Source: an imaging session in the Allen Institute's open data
# Three somatostatin cells that burst when the eye jumps, but wait while a picture is flashed

Three inhibitory neurons in this mouse's visual cortex seemed to have little use for the pictures it was shown. The flashes, if anything, quietened them. Yet about six times a minute they produced large bursts, often together, even in front of a blank screen. The bursts followed saccades, the quick jumps of the eye. If a saccade fell just after a picture had appeared, the burst waited until the picture was gone.

Most of their neighbours, carrying the same genetic label, did nearly the opposite. They responded to particular pictures, and many responded more strongly when their best picture was repeated. One label thus covered at least two very different patterns of activity.

## The cells and the experiment

Somatostatin (Sst) interneurons are known to collect excitation from nearby pyramidal cells and to return inhibition mainly to their dendrites. Their excitatory synapses strengthen during a train of spikes, so they favour sustained activity (J Neurosci 2023, PMC10601374). They also inhibit, and are inhibited by, a second class called VIP interneurons (eLife 2020, PMC7591255).

Here 56 Sst-labelled cells in one four-month-old male mouse reported their activity through the calcium indicator GCaMP6f, imaged about 11 times a second for 75 minutes. Twelve lay in primary visual cortex (V1), at nominal depths of 275 and 350 µm. The other 44 lay in the neighbouring lateromedial area (LM), at 75, 175 and 275 µm. Response sizes below are percentage changes from resting fluorescence.

The mouse had been trained to report picture changes, but on this day it only watched, with its head fixed and without reward. It had met these eight photographs in just one earlier session. For an hour, a picture appeared for 0.25 s, followed by 0.5 s of grey. Each was repeated about ten times or more before another replaced it. There were 349 such switches, and 186 flashes were left out. Five minutes of grey came before and after, and the session ended with ten showings of a 30 s film. The mouse ran on its wheel about half the time.

## Three cells that follow the eye

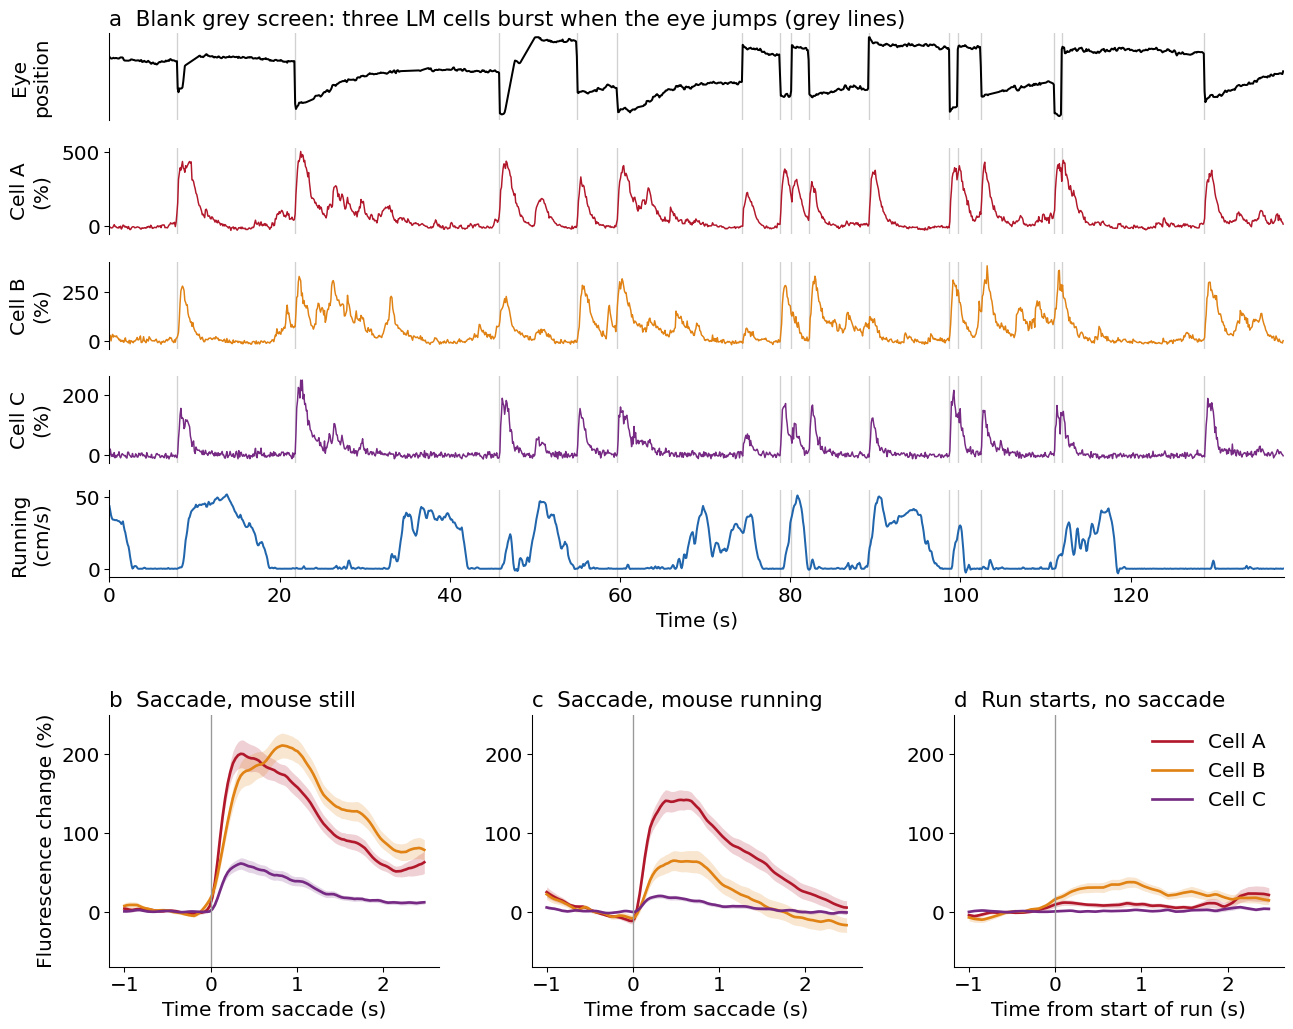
**Saccades drove a small group of LM cells.** The eye made 417 clear horizontal saccades before the film. Three cells at 275 µm in LM, called A, B and C here, answered isolated saccades with average peaks of 190%, 148% and 46%. They reached half their peak 0.13 to 0.19 s after the eye moved. Of their large bursts, 92%, 62% and 94% came directly after a saccade, where chance would give 7%. Saccade times and directions predicted 51 to 63% of their activity fluctuations in held-out stretches of the recording. The pictures predicted about 2% or less.

Saccades often accompanied the start of a run, so these cells could pass for running cells. But the two events also occurred apart (panels b to d). Averaged over the first 0.8 s, cell A rose by 172% after 40 saccades made while the wheel stayed still. It rose by only 9% after 56 running starts without a saccade. For cell B the figures were 158% and 29%, and for cell C, 49% and 1%. Running, pupil size, brain movement and pictures together predicted only 19 to 35% of the fluctuations.

The bursts belonged to the cells themselves. Over the same 0.8 s the neuropil, the surrounding mesh of labelled fibres, rose by only 8 to 10%, and no other cell in that plane rose by more than 9%. Thirty more cells across V1 and LM showed significant increases after saccades, but none averaged more than 13%.

Cell A answered both directions of saccade, while B and C responded three to four times more to one. That direction was used almost only when the wheel had stopped, and the other mostly during running. Direction and body state therefore cannot be separated.

Even with the wheel still, the brain shifted slightly with nearly every saccade, although shifts without a saccade raised these cells by 6% or less. Head-fixed mice try to turn their heads as they make saccades (Curr Biol 2020, PMC7284311), so the trigger could be that whole orienting movement.

Other work makes a non-visual source plausible. Mouse V1 receives a saccade signal from the pulvinar nucleus of the thalamus that survives silencing of the retinas (Nature 2022, PMC9534749). In a large survey, Sst cells were the most often saccade-responsive of all lines examined, at 22% (eNeuro 2023, PMC10506534). The three cells here did burst on the blank screen, but this does not prove a motor signal. A saccade still sweeps the screen's edges across the retina, and the bursts came no sooner than other cells' responses to pictures. Vision could also drive cell A strongly. One moment of the film raised it by about 400% on all ten showings, twice its typical saccade burst. Cell C had a favoured moment too.

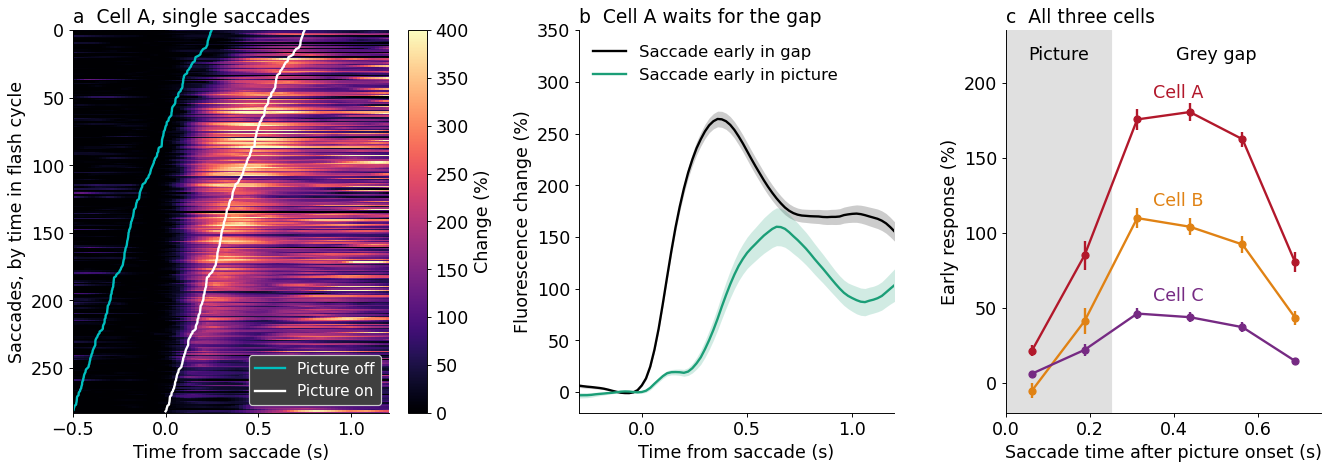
**A picture held the burst back.** If the bursts came from the picture sliding across the retina, they should be largest while a picture was showing. The reverse happened. After 108 isolated saccades in the first half of the grey gap, cell A rose by 178% within 0.1 to 0.3 s. After 30 in the first half of a flash, it rose by 21%. Cell B's early response fell from 106% to nothing, and cell C's from 45% to 6%. These differences are beyond the ordinary dip that each flash caused, and they held for both saccade directions.

The burst was postponed as well as weakened. Cell A reached half its peak at 0.38 s instead of 0.14 s, a delay about as long as a flash. It then climbed to 160%, against 264% for saccades in the gap. Conversely, a burst already under way was cut short by the next picture and partly resumed afterwards. In panel a, the bright band of activity follows the slanting lines that mark the grey gap.

Even with the eye at rest, flashes pushed cells A and B down, and all eight pictures suppressed them. When a flash was omitted, they stayed near their gap level. They gave no burst for the missing picture.

The simplest reading is that a saccade supplies excitation lasting at least several hundred milliseconds, while a flash brings fast, broadly tuned inhibition that overrides it. The source of that inhibition is a guess. Picture-driven VIP cells or other Sst cells are candidates, and a withdrawal of excitation would look the same. During the flashes, the targets of these three cells should therefore be inhibited most when the eye has just moved and the screen is empty. The film responses show that not every visual scene suppresses them.

## What the pictures did to the majority

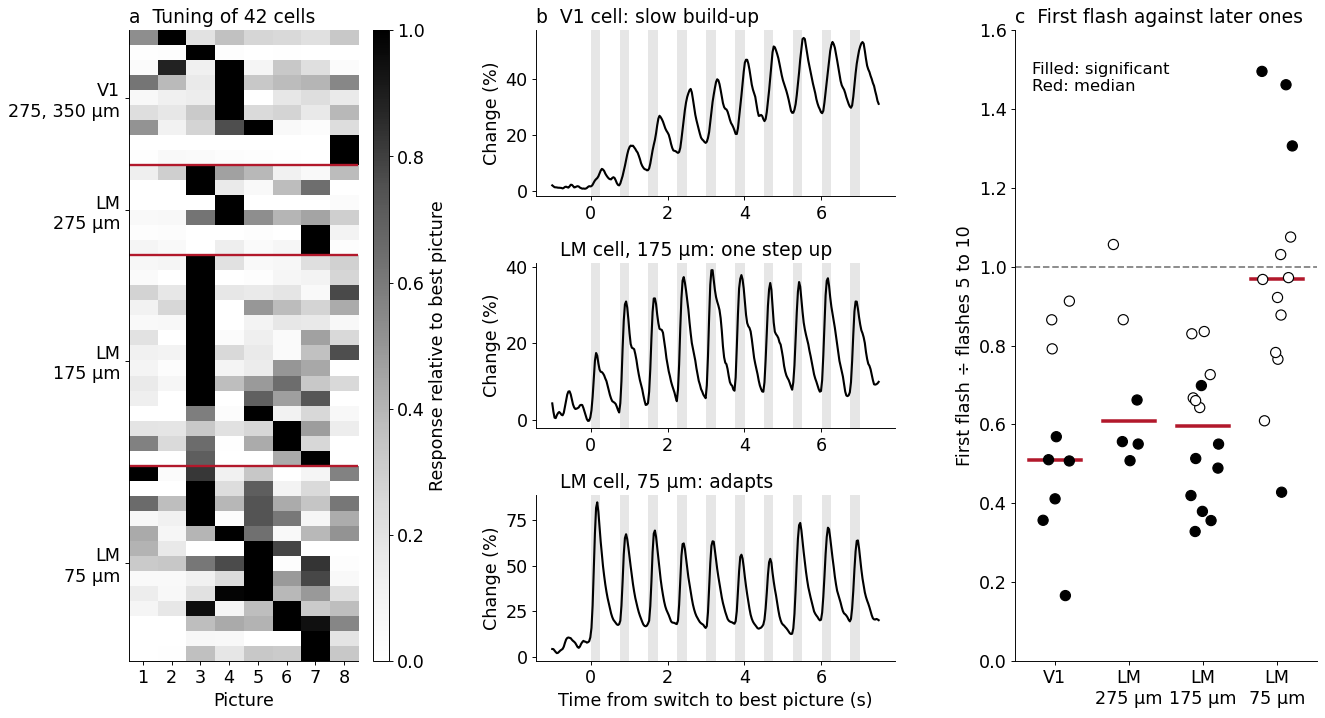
**Most cells were selective, and five responded to a single picture.** Pictures clearly excited 42 of the 56 cells, typically reaching half their peak 0.14 s after onset. Of these, 41 had the same best picture in two independent halves of the trials. The typical cell's second-best picture gave 62% of its best response. Median sparseness was 0.56, on a scale where 0 means equal responses to all pictures and 1 means a response to only one.

In five cells, three in V1 and two in LM, the second-best picture gave less than a tenth of the best response. Two of these answered at least 98% of the flashes of their picture. The typical cell was far less dependable, rising clearly above its grey-screen fluctuations on 41% of its best flashes. Together the 56 cells identified the picture on 91% of single held-out flashes, against 12.5% by chance.

Neighbours could share a preference. At 175 µm in LM, 10 of 14 driven cells preferred the same picture, and 8 still did after a deliberately excessive subtraction of neuropil. Cells in one patch see the same part of each photograph and probably sample the same pyramidal cells. A high threshold on that pooled input could produce the single-picture cells, although the indicator's weak sensitivity to sparse firing also exaggerates selectivity.

**Repetition strengthened responses to the best picture, except in the shallowest plane.** Cortical neurons commonly respond most to a new stimulus and then adapt. Among the 29 driven cells at 175 µm and deeper, 28 responded less to the first flash of their best picture than to flashes five to ten, 18 of them significantly. The first response was a median 0.56 of the later ones after allowing for fluorescence left over from the preceding flash, and about 0.8 without that allowance. The other seven pictures, taken together, showed almost no growth, with a ratio of 0.95.

For the typical cell, the increase was complete by the second flash, 0.75 s later. A few V1 cells took much longer. In one, the response added by each flash grew from 5% on the first to 30% on the seventh, some 4.5 s later, riding on a growing leftover (panel b, top).

The ratio was about 0.6 during running, at rest and away from saccades, and it was similar in both halves of the hour. The neuropil around each cell showed little growth for the same picture, with a ratio of 0.93. How strongly the previous picture had driven a cell made no detectable difference to its first response to the new one.

Leftover calcium could make the indicator more sensitive and mimic a build-up. Omitted flashes argue against this as the whole explanation. In the 19 cells with significant growth across all planes, an omission let the leftover fluorescence fall to 28% of its usual level. The next response still kept 79% of its full size, compared with 51% for a first flash. Some trace of the repeated picture therefore outlasted 1.25 s of grey. The omission itself excited none of the picture-driven cells. Five other cells crept upward, four of them cells that flashes normally suppressed.

The 13 driven cells at 75 µm in LM behaved differently, with a median ratio of 0.97. All three significantly adapting cells lay there. One of them responded more than twice as strongly after an omission, as if rested. With only one plane at this depth, the contrast could reflect layer, cell subtype or local circumstance.

Strengthening synapses onto Sst cells are a natural explanation for the quick step. A climb over several seconds may need a network process, such as fading inhibition from VIP cells. Others have found both sensitizing and depressing Sst cells in V1 (Nat Commun 2022, PMC8873261), and Sst activity that grows as a stimulus becomes familiar over days (J Neurosci 2021, PMC8287992). Here the growth came anew with each run of a recently introduced picture, without any task. It could help suppress repeated input while letting a change pass, but pyramidal cells were not recorded.

**Running raised responses, and gaze largely explained two exceptions.** During running, 36 of the 42 driven cells responded more to their best picture. The median gain was 1.4-fold, or 1.6-fold with eye position restricted to a narrow range. This agrees with reports that locomotion enhances the visual responses of Sst cells (eLife 2016, PMC5030095). Three further cells followed running even on the blank screen, sitting 25 to 38% above baseline during runs and 4 to 5% at rest. Most pictures suppressed them, so they resemble the saccade cells with a different movement as their drive.

Two of the single-picture cells lost half to two-thirds of their response during running. But the eye sat in a different position during runs, and gaze alone had a large effect. With the mouse at rest, one of them responded by 124% with the eye to one side and 25% with it to the other. Shifting the gaze probably moved the effective feature out of its receptive field. At matched eye positions and times in the session, running cost these cells only a fifth to a quarter of their response.

Unexpectedly, one picture set the mouse running. From the same starting speed, its arrival left the mouse 16 cm/s faster than the other seven did. From a standstill, the mouse ran after 19 of 26 switches to this picture and 23 of 125 switches to the others. The reason is unknown. Two V1 cells responded only to this picture, but they did so at rest too, and stayed silent during runs with other pictures. Their selectivity was visual.

## Cells that the pictures missed

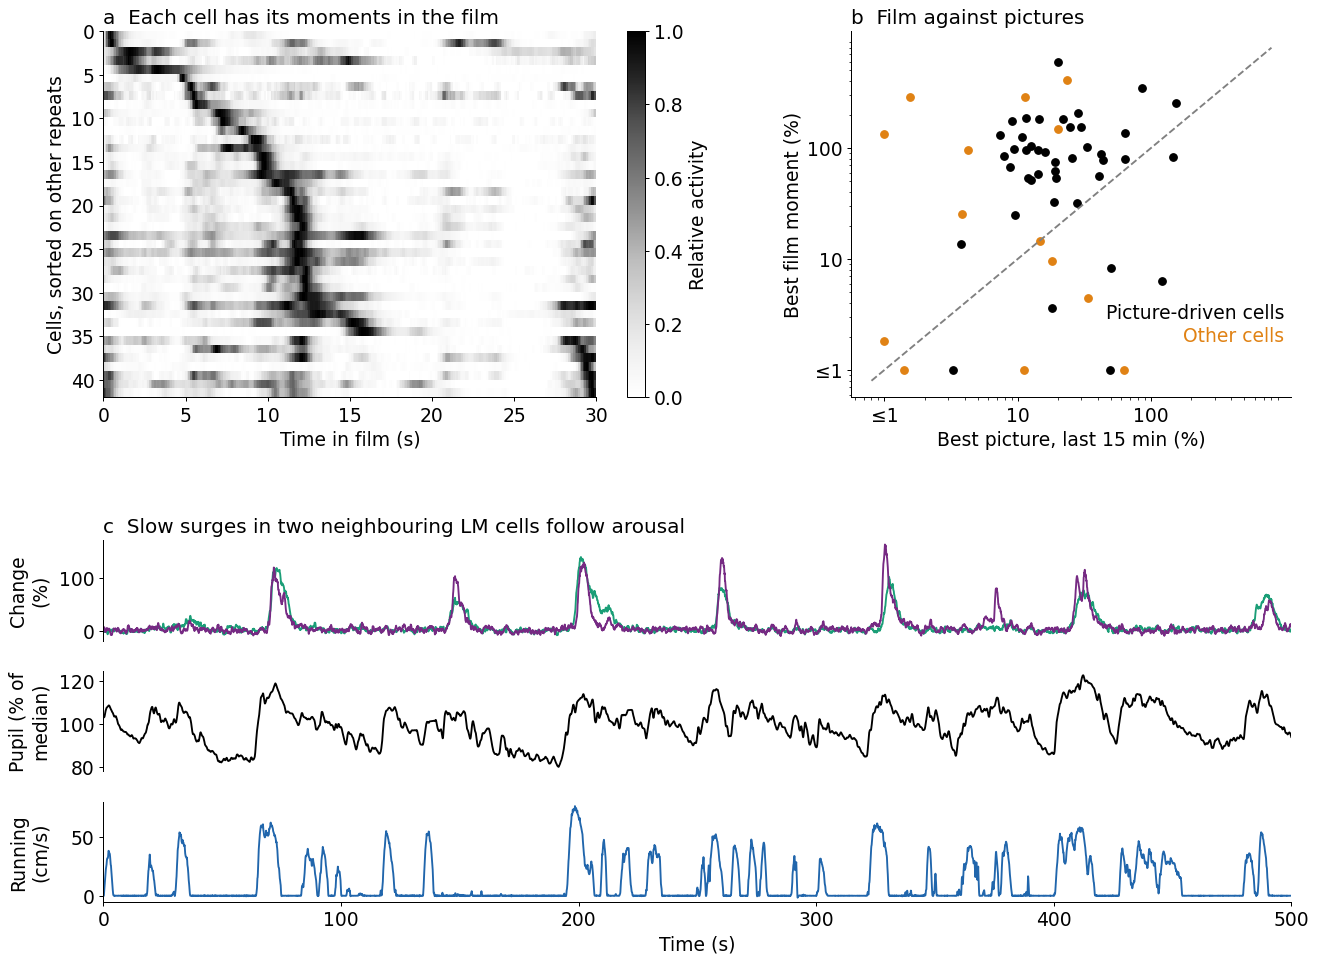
**The film revealed responses that eight pictures could not.** The film reliably drove 42 cells. Their time courses were highly repeatable, with a median correlation of 0.96 between the averages of odd and even showings. A typical cell stayed above half its peak for only a tenth of the film. The peaks clustered in time: only one fell between 16 and 28 s.

Seven of these cells came from the 14 outside the picture-driven group, and three of the seven had barely responded to any picture. The others were saccade cells A and C, one of the running cells, and a V1 cell that answered a single picture late, in the grey gaps after it.

Across all cells, the best film moment gave a median four times the response to the best picture, measured in the last quarter-hour of flashes. One superficial LM cell produced just three large events in the first 70 minutes, then responded on all ten showings, by 126 to 622%. The reverse also occurred, as the two gaze-sensitive single-picture cells had no reliable film response.

Sustained, moving input probably suits the strengthening synapses onto Sst cells. The comparison favours the film, however. It offered many more scenes, calcium accumulates during continuous stimulation, and the pupil was wider. The mouse also tended to run at the same points of the film, and the difference shrank to between two- and threefold on showings when it was still at a cell's best moment. The safe conclusion is that silence during eight pictures says little about whether an Sst cell is visual.

**A few cells had rare events tied to movement and arousal.** One cell at 75 µm in LM had no clear average response to pictures or film. In 70 minutes it produced 20 giant transients, typically about 400%, and 18 came during running. Thirteen came within 1.2 s of a saccade in the direction used during runs, where chance in a running mouse would give about two. Since there were 208 such saccades, the cell ignored most of them.

The screen mattered too. Most of these transients climbed during the grey gap, and 17 peaked within 0.13 s of a flash's scheduled start. This cell may be a high-threshold relative of the three saccade cells, likewise cut short by pictures.

Two adjacent cells at 175 µm in LM had a far slower signal (panel c), and responded weakly or not at all to pictures. They came into focus gradually and showed no surges in the first quarter-hour. They then produced 23 and 34 before the film, 20 of them shared. Each typically lasted 5 to 8 s, and they recurred about 80 s apart, on the final grey screen as well. On average a surge followed a quiet spell with a small pupil, and began about 6 s after the mouse started running and the pupil widened. Most runs produced none.

A lag of seconds and a need for rest between responses are known features of calcium signals in astrocytes, a type of glial cell (Function 2023, PMC10278990). One of the two also sat in a fuzzy halo several cell bodies wide, as an astrocyte would. These surges may therefore be calcium released from internal stores by an arousal transmitter, rather than spiking. That is a guess. The two could be labelled glia, parts of a single cell or unusual neurons.

## How far this goes

These results come from one mouse, and the saccade finding rests on three cells in one plane. Some visible cell bodies were not measured, so the fractions probably favour active cells. The focus also drifted: 38 of the 56 cells, mostly in the two upper LM planes, changed more than twofold in brightness relative to their surroundings. Slow changes over the hour therefore cannot be read as learning, and absolute response sizes are rough. The saccade, repetition and running comparisons are between events interleaved throughout the session, which protects them from the drift. Cells lying above one another in different planes had unrelated activity, so there was no sign of double counting.

Within those limits, the Sst-labelled cells in this cortex had different triggers. The majority signalled which picture was present, more strongly when the mouse ran and, in many deeper cells, when their best picture had just been seen. A small minority signalled that the eye or body had moved, and flashed pictures turned them down. Whether the two groups are different molecular subtypes remains open, especially as up to a tenth of the cells labelled in this mouse line are fast-spiking interneurons of another class (Front Neural Circuits 2013, PMC3857604). So does the question of whether the first group silences the second.

